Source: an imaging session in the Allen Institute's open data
# The neuron that fell quiet and the ensemble that quit: eleven minutes in mouse motor cortex

A mouse was given control of a water port through a single neuron in its motor cortex. It earned water on 56 of 67 trials, which looks like success. Yet the neuron hardly fired. It was a cell that came alive when the mouse had nothing to do and nearly shut down during the task. The port crept forward anyway, pushed mostly by measurement noise.

That accident made a different experiment. The surrounding cortex was faced with a reward that approached more or less by itself, a little slower every minute. Many of its neurons tracked the approach. Then, at about the thirty-second trial, a tightly coordinated group of them all but stopped, although the water kept coming and the mouse kept drinking it.

## The circuit and the task

Excitatory neurons in layer 2/3 of primary motor cortex combine input from sensory cortex, frontal cortex and thalamus. They excite one another and the deeper neurons that carry commands out of the cortex. Here 281 of them were imaged about 120 µm below the surface in a seven-month-old, head-fixed male mouse. They carried the calcium indicator jGCaMP8s, which brightens when a cell fires. Responses are given as percentages above resting brightness. The neuropil, the mesh of axons and dendrites between the cell bodies, glows too, and reports the summed activity of local fibres.

One further cell, the conditioned neuron, controlled the port. On each trial the port withdrew and a tone sounded. Whenever the cell's brightness exceeded a threshold, the port could step closer, about 0.4 seconds later. Thirteen steps within ten seconds brought it into position, and a lick then released water. In published work with this task, mice typically raise the conditioned neuron's activity about twofold within 40 trials, and brief bursts from that cell deliver most of the port's movement (Daie and colleagues, 2026, preprint).

The task lasted 11.4 minutes, leaving aside a brief restart. On either side lay about two minutes of rest and a 19-minute mapping period, in which small groups of cells were stimulated with light and there was no task. Fifty cells, including the conditioned neuron, were followed through all five periods; the full field is missing for trials 46 to 50. The mouse's earlier training is not known. Body movements and pupil size were not available, which limits every explanation offered below.

## The conditioned neuron prefers a quiet cortex

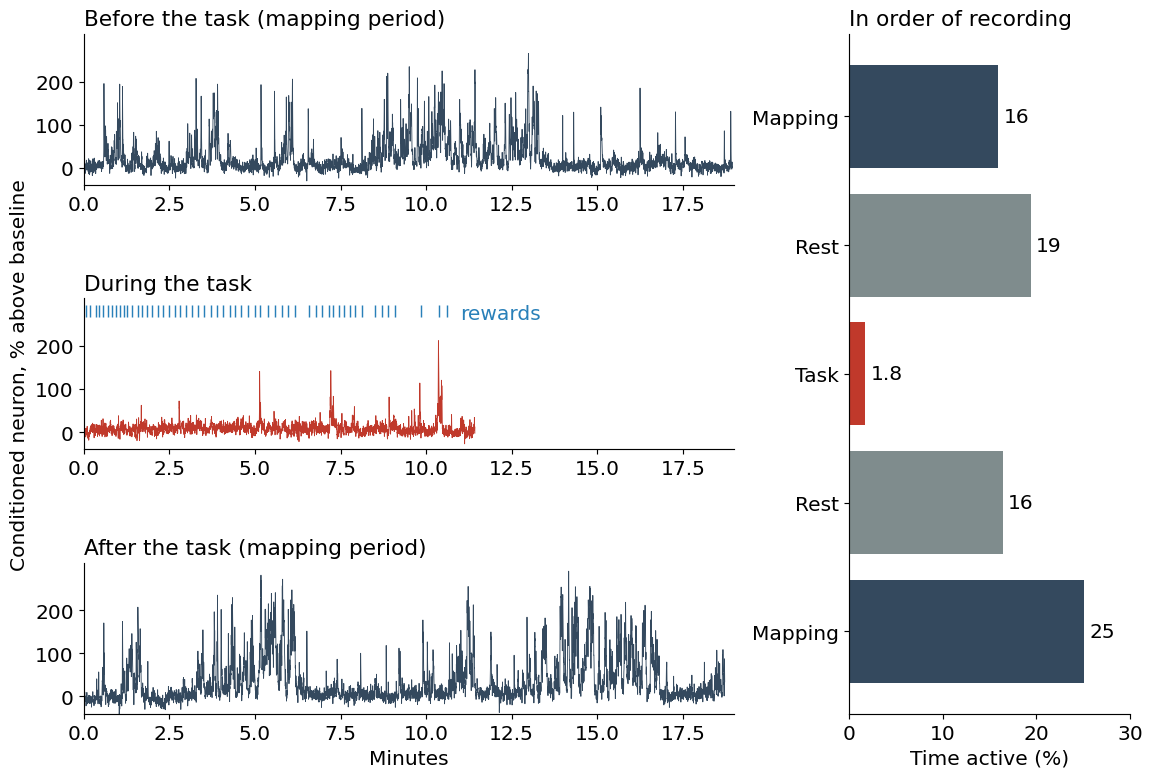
Outside the task, the conditioned neuron was busy. It was active, meaning more than 50% above its baseline after allowing for background glow, for 16% and 19% of the two periods before the task. It was active for 16% and 25% of the two periods afterwards. During the task the figure was 1.8%. No other cell among the fifty was suppressed as strongly. Conditioned neurons are normally chosen for being active beforehand, but this one's recovery shows that it had not merely been picked during a lively spell, damaged or lost from view. It also ran against the population, which on average was somewhat more active in the task than at rest.

Its activity came in bouts of repeated bursts, lasting from seconds to about three minutes and separated by long lulls. The bouts avoided times when the rest of the field was most restless. In the first mapping period, the cell was active 22% of the time when shared activity fluctuated least, and 4% when it fluctuated most. In the second the figures were 31% and 14% (p below 0.05 in each). During the task, shared fluctuations were typically larger than in most of either mapping period. Stimulating light may have triggered some bursts, but the contrast with the task holds for plain rest too, where each period caught one main bout.

The likely explanation is that this cell fires during quiet wakefulness and loses its drive, or is inhibited, when the animal becomes alert and moves. Such cells are known in deeper motor cortex, where movement reduces the voltage fluctuations that make some neurons spike (Schiemann and colleagues, 2015). If that applies here, the task set a trap: the state in which a mouse works for water was the state that silenced the neuron needed to get it.

The silence seemed to ease. The cell produced 2 bursts in the first 31 trials and 12 in the remaining 36, bunched on a handful of trials. That could be the beginning of learning. But no more than 9 of the 14 bursts began while the port was travelling, about what chance predicts, since travel filled 60% of the time. A mouse drifting toward a calmer state would produce the same increase.

## Noise moved the port, and dimming stopped it

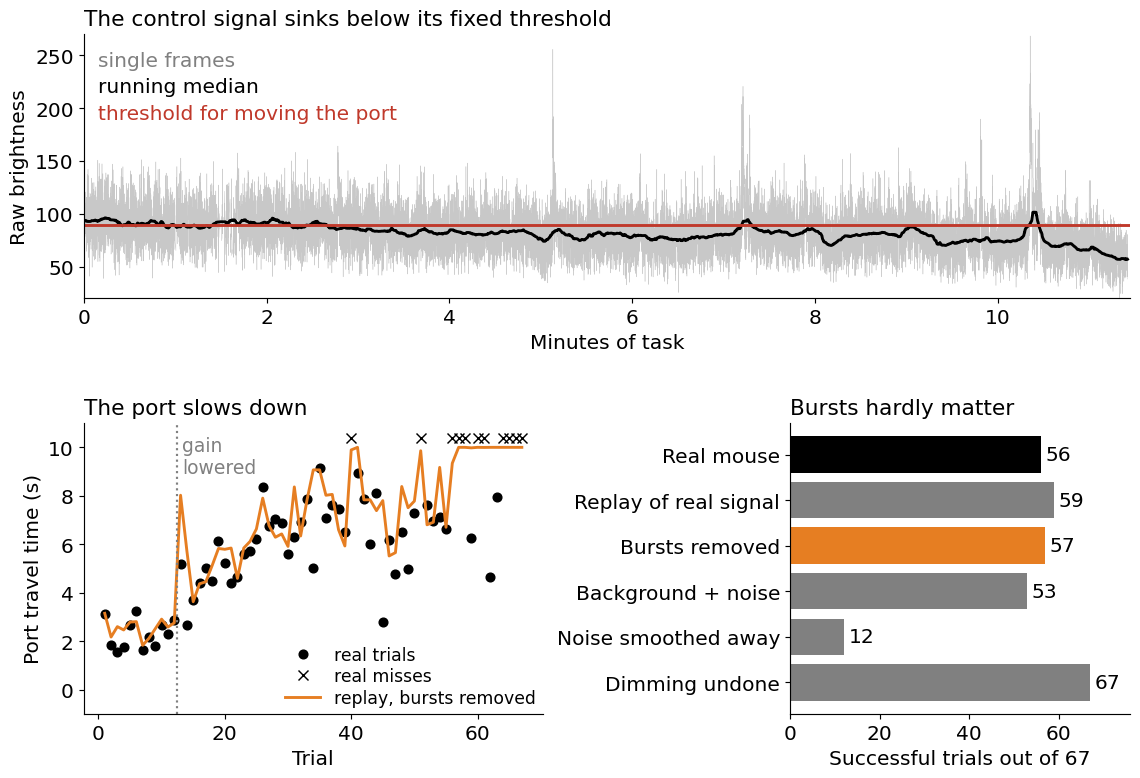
The threshold sat almost exactly at the cell's starting brightness, and single-frame measurements scattered around that level by about 19%. Upward flickers moved the port, while downward flickers cost nothing. A silent cell could therefore earn water.

Replaying the recorded signal through a simple model of the port, fitted to these trials, reproduced the real travel times closely (correlation 0.96) and gave 59 successes against the real 56. With the neuron's bursts removed, it still gave 57. Background glow plus random noise gave about 53. Keeping the bursts but smoothing away the flicker left only 12. The bursts did matter on a few occasions: two of the last three successes came on trials that had one.

The signal also rose by about 11% before early rewards, which could pass for deliberate control. But the background across the field rose by 14% at the same moments. The conditioned neuron added nothing detectable to the glow around it. The glow itself gave the port a modest push. In trials 14 to 31, the last steps came 0.38 seconds apart against 0.53 for the first, a speeding-up that vanished when the replay held the glow steady.

Performance worsened for equally impersonal reasons. Median travel time was 2.2 seconds over the first twelve trials. The gain of the interface was then cut almost threefold, and travel took 5.6 seconds over trials 14 to 31 and 7.1 seconds over trials 32 to 55. Meanwhile the whole field dimmed, by about 16% in a typical cell, and the control signal sank about 20% below its threshold. Nine of the last twelve trials failed. With the dimming undone, the replay succeeded on all 67. Bleaching, an optical change or blood flow could each have contributed to the dimming.

For the circuit, this means that reward depended very little on the chosen cell's firing. A learning rule that strengthens whatever preceded reward would have had little reason to single that cell out.

## A large population follows the approaching port

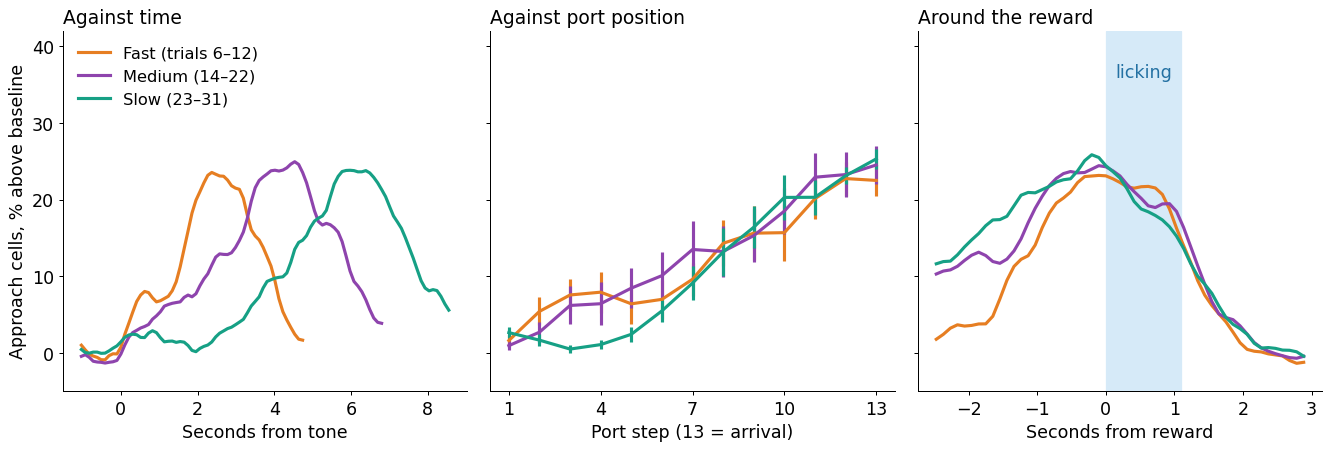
The neighbouring neurons were far from indifferent. During the first 31 trials, 127 of the 281 cells (45%) were reliably more active in the two seconds around reward, and 15 were less active. These approach cells were scattered across the field among unresponsive ones. Some of their signal is shared with the neuropil, and a stricter allowance for it leaves 81 cells (29%). Allowing for sideways brain motion leaves 99.

The slowing of the port suggests what the cells followed. On fast trials, with 2.3 seconds of travel, their joint activity reached half its peak about 1.5 seconds after the tone. On slow trials, with 6.3 seconds of travel, it did so after about 4.5 seconds. In both cases the port had reached roughly the same place, on average step seven or eight of thirteen. The peak stayed near 25% whatever the speed.

Over trials 6 to 31, port position predicted 55% of the variance in this activity on held-out trials. Time remaining until arrival predicted 39%, and time since the start of the trial only 27%. The first five trials lacked the orderly rise, and including them leaves position barely ahead of time to arrival (43% against 38%). The cells therefore followed the port's progress more than a fixed clock, although influence also ran the other way, since the glow that rose with them hurried the port.

The activity was not simply a response to water or tongue contact, because it led the first recorded lick by a median of 1.3 seconds. Its start varied widely, from 0.5 to 4.2 seconds before reward, so the smooth ramp is partly an average of more sudden rises. Its end was more orderly. It fell to half about 1.2 seconds after reward, just as the licking bout finished, and longer bouts went with later endings (rank correlation 0.49).

These cells thus behave as though sensory evidence of a nearby port releases an action, which is held until drinking is over. In the published version of the task, a pole on the port gives the whiskers information about its distance, so touch is a plausible trigger. Whether the cells carry the sensation, an expectation of water or the movement it provokes cannot be settled from position alone.

## Thirty cells quit together

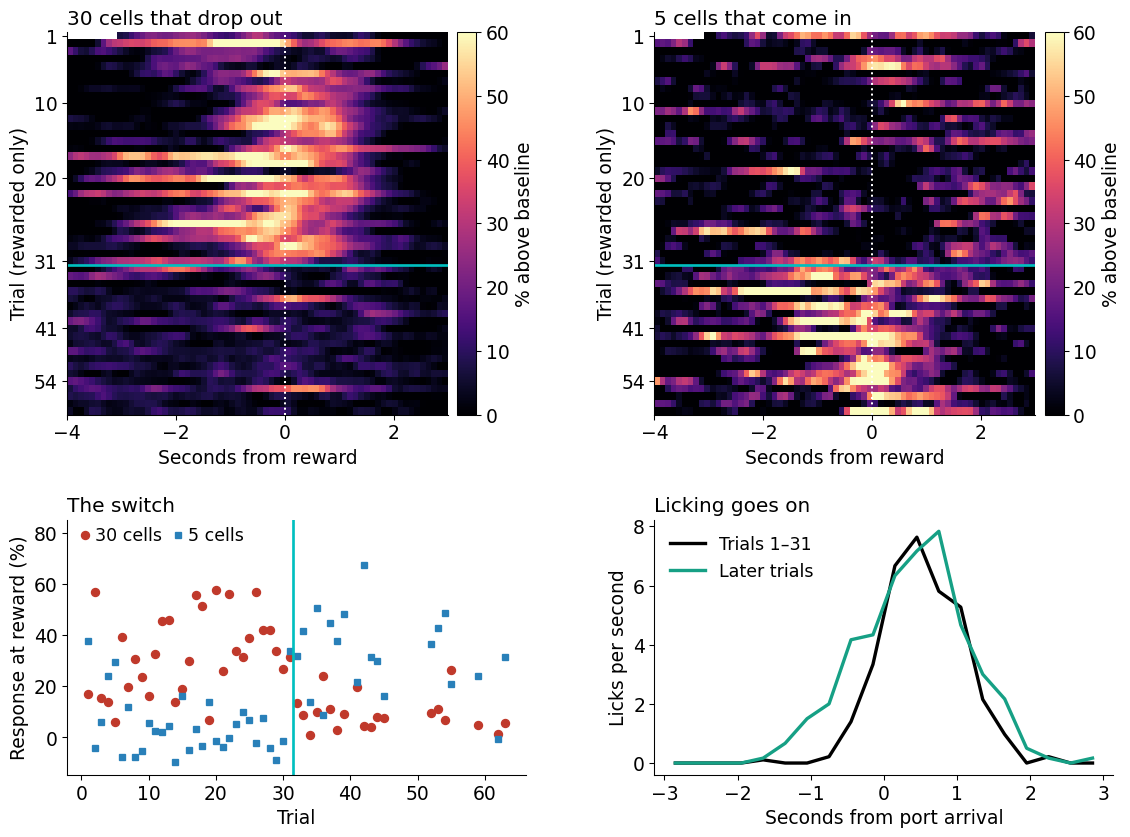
The population's pattern around reward changed at about trial 31 or 32, by more than in any of 2,000 random reorderings of the trials. Afterwards only 37 cells (13%) responded reliably around reward, compared with 107 in an equal number of trials just before. The neuropil's response fell from 18% to 10%.

Most approach cells weakened, and a core of thirty nearly stopped. Their average response exceeded 20% on 22 of the first 31 trials, but on only 2 of the 20 later rewarded trials that were imaged. Picking cells for a decline exaggerates it, so the fairest size comes from trials not used to pick them: a fall from 27% to 7%. A single step describes the change about twice as well as a steady decline does (45% against 22% of the variance), though a fall spread over five trials fits as well as the step.

The dull explanations fit poorly. The cells did not leave the focal plane: across the switch their resting brightness fell by under 3%, much like that of other cells. They could also still respond. On trials 36 and 55, about half of them fired together again, at roughly three-quarters of their usual early strength. Slow trials were not the cause, since among trials with five to eight and a half seconds of travel the response was 39% before the switch and 9% after. Nor had rewards dried up. The mouse succeeded on 22 of the next 24 trials, and its first failure came only on trial 40.

The mouse had not lost interest in water either. It collected the reward within about a tenth of a second of arrival, both before and after the switch, and made about nine or ten licks afterwards. Licks made before arrival actually increased, from 1.5 to 3.9 per trial, although that trend had begun earlier. Licks register only when the port is within reach, and a slower port lingered there longer, but the tongue also first met it about one step sooner.

Five cells changed in the opposite direction, from 4% to roughly 20% on held-out trials. So small a group deserves caution, but it had a clear behavioural partner. Its activity grew with the number of early licks on a trial, both before the switch (rank correlation 0.45) and after it (0.78). The thirty cells had no reliable relation to these licks. This patch of cortex therefore holds at least two separable signals around reward, one tied to early licking and a larger one that the recorded licks do not explain.

My best guess is that the thirty cells belong to an optional movement, such as bracing or reaching with a forelimb as the port comes near. The mouse may have dropped that habit and simply licked sooner. This would explain why the ensemble fades as a unit and can return for one trial, which would be odd for gradually weakening synapses. It would also explain why the ensemble was weak on several of the earliest trials. A change in arousal is a live alternative. Mice are known to move between performance states that last minutes and are predicted by pupil size and uninstructed movement (Hulsey and colleagues, 2024).

Two circumstances may have prompted the change. The wait had about tripled, making any sustained effort more costly. And on trial 28, the water valve's opening time was raised by half. One switch in one mouse cannot show whether either mattered.

## The start of a trial brings a separate, faster signal

The tone and the withdrawal of the port evoked a much faster response. The neuropil brightened on 58 of 60 trials, by a median of 11%, completing most of its rise within about 50 milliseconds. Cell bodies took a smaller part. Forty-five (16%) responded reliably, and only 16 did so under the stricter allowance for neuropil. This suggests a broad volley of input that makes few local cells fire strongly. A pathway from the midbrain through the thalamus is known to bring auditory go cues rapidly to motor cortex (Inagaki and colleagues, 2022), and is one candidate source.

This response survived the switch. Following a rewarded trial, it measured about 11% before the switch and 14% afterwards. Whatever silenced the thirty cells had not made the cortex generally unresponsive. A drop in arousal remains possible, because cortical responses to sound and touch are often larger in a still animal than in an active one.

The rise was smaller after a failure. From trial 40 onward, it was 10% following a success but only 4% following a failure (12 and 10 trials, p = 0.02). That need not be a memory of reward. After a failure the neuropil tended to be bright already, about 9% above baseline against 2% after a success, and the tone took it to a similar level, near 15%, in both cases. A failed trial has no pause for drinking, so the next one probably interrupts a mouse that is still trying, and the input reaches a circuit that has not settled.

## The ensemble is nearly invisible at rest

Activity was sparse throughout. The median cell produced 2.4 detectable calcium events a minute before the switch, 1.9 after it and 1.2 during the rest that followed, though finding cells in the task recording favours those active then. A typical event in the task peaked about 70% above baseline and stayed above half its height for about a second. Such events probably reflect bursts, with many single spikes going unseen. On average 8% of cells were in an event at any moment of the task, and 5% at rest. Even around early rewards the figure was only 13%. The broad approach response was thus assembled from cells that each fired strongly on only some occasions. No small elite dominated, as the busiest tenth of cells produced about a quarter of the events.

Cells kept some of their individual character across states. Those more active in the task tended to be more active at rest afterwards (rank correlation about 0.5). The core's partnerships largely dissolved. Pairs among the thirty cells had an average correlation of 0.27 in the early task, a value helped by how they were chosen. It fell to 0.05 after the switch and 0.025 in the later rest, only slightly above the 0.01 of arbitrary pairs. On a typical early trial, 16 or 17 of the thirty were active at once. In four and a half minutes of rest, the count never reached ten.

A strongly self-exciting group might be expected to ignite now and then by itself. This one did not, which favours the idea that a shared input, present only during a particular action or state, binds its members together. The rest periods were short, however, and rare reactivations could have been missed.

## What the session suggests

This one session shows that a layer 2/3 neuron's activity at rest can be a poor guide to its activity in a task. The liveliness of the conditioned neuron all but disappeared when it was needed, while the task's most striking ensemble gave almost no sign of itself at rest. It also shows that the strongest part of a reward-timed pattern in motor cortex can fade while the mouse goes on collecting the reward. A plausible common cause, inferred here and not measured, is that the animal's state and choice of movement select which of these neurons take part, and can change that selection within a few trials.

